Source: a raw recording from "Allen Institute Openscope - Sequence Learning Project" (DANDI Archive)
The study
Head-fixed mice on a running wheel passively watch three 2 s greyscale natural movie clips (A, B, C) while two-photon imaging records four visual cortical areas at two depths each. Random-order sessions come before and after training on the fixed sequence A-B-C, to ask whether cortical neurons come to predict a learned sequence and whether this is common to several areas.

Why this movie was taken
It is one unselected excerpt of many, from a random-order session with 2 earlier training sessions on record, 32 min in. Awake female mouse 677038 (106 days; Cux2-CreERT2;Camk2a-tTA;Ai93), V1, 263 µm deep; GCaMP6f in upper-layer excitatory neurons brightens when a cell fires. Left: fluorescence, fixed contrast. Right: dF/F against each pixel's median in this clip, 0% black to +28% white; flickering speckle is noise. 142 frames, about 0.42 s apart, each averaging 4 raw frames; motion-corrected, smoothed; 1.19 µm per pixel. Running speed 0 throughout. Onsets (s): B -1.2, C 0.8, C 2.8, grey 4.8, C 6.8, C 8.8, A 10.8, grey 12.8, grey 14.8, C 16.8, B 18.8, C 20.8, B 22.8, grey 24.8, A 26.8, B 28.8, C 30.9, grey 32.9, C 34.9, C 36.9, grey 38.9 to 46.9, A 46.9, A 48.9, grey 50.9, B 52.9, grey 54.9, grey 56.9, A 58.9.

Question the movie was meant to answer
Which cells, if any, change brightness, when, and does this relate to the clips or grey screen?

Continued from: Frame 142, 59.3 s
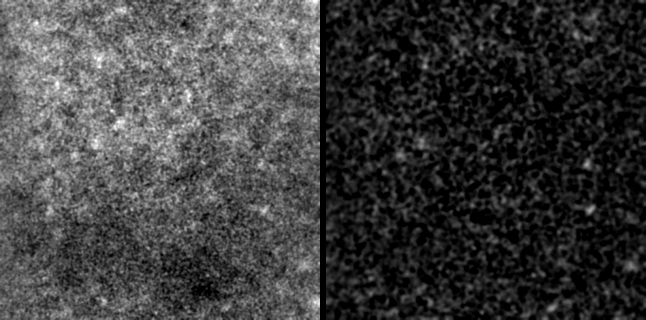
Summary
In upper-layer V1, Cux2-lineage pyramidal neurons combine visual input with recurrent and feedback input, and inhibition typically keeps their firing sparse. GCaMP6f brightens as spikes admit calcium, then dims as calcium is cleared. In this stationary mouse, most neurons stayed near the noise while single cells or small groups brightened for one to a few frames, over a background that rose and fell with the clips.

During clips, likely bursts included a side-edge cell late in B (0.4, 24.8 and 30.3 s), a central cell through one C (2.9 to 4.6 s), at least seven cells together as C replaced grey (16.8 s), the spot left of centre across the switch from C to B (18.9 s), a strong pair in C (35.7 s) and four cells late in A (48.3 s). During grey, a low soma fired at 13.0 to 13.4 s, a local cluster at 15.1 s, a cell right of centre from 45.4 to 46.2 s, and a pair at 57.2 s. The tissue shifted by less than a micrometre and kept its sharpness, so movement does not explain these events.

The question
Yes for the population, only tentatively for single cells. Soma brightening was about twice as frequent during clips as during grey (roughly 5 against 2 onsets per 2 s presentation). Field-wide background followed the clips: it was high as A began and then fell, peaked about half a second into C, and stayed raised from about 0.5 to 1.3 s into most B clips. Clip and phase accounted for about 48% of its variance, against about 21% when the timing was shifted. Patterns of local activity were slightly more alike between repeats of one clip than between different clips.

Single cells were unreliable. The best candidates are the side-edge cell, late in three of five B clips and never in grey; one cell 0.5 s into two of four A clips sampled there; and two of the late-A cells, which returned at 50.9 s. With so many cells and so few trials, some repeats could be chance. Clear firing at 45.8 and 57.2 s, well into grey, shows that a clip was not required. Learned expectation cannot be tested here.

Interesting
1. The background carries the clips more reliably than any one soma. Two other recordings of this mouse, 14 days earlier and 10 days later, show similar B and C time courses and an early peak in A, while the B rise was much weaker in the lateromedial area of another mouse. The change scales with local fluorescence, which argues against stray screen light, so I am fairly sure it is mainly visually driven neuropil, as known in V1 (PMC5519560). Recording with the eye covered and the screen on would test this.

2. Small groups brighten together at 16.8 s, as the clip changed, and in grey at 15.1 and 57.2 s. They could be recurrently coupled ensembles or cells sharing a state-related input. I am sure of the co-activation but unsure of any coupling. Correlations across long grey periods, compared with shuffled data and pupil size, would test this.

3. Active cells turn over quickly and return only sometimes, even in back-to-back A clips. This could reflect low response reliability, adaptation or missed spikes; in this mouse line, events of one or two spikes often go undetected in wide-field imaging (PMC8060029). Following segmented cells across all trials at full frame rate would separate these.

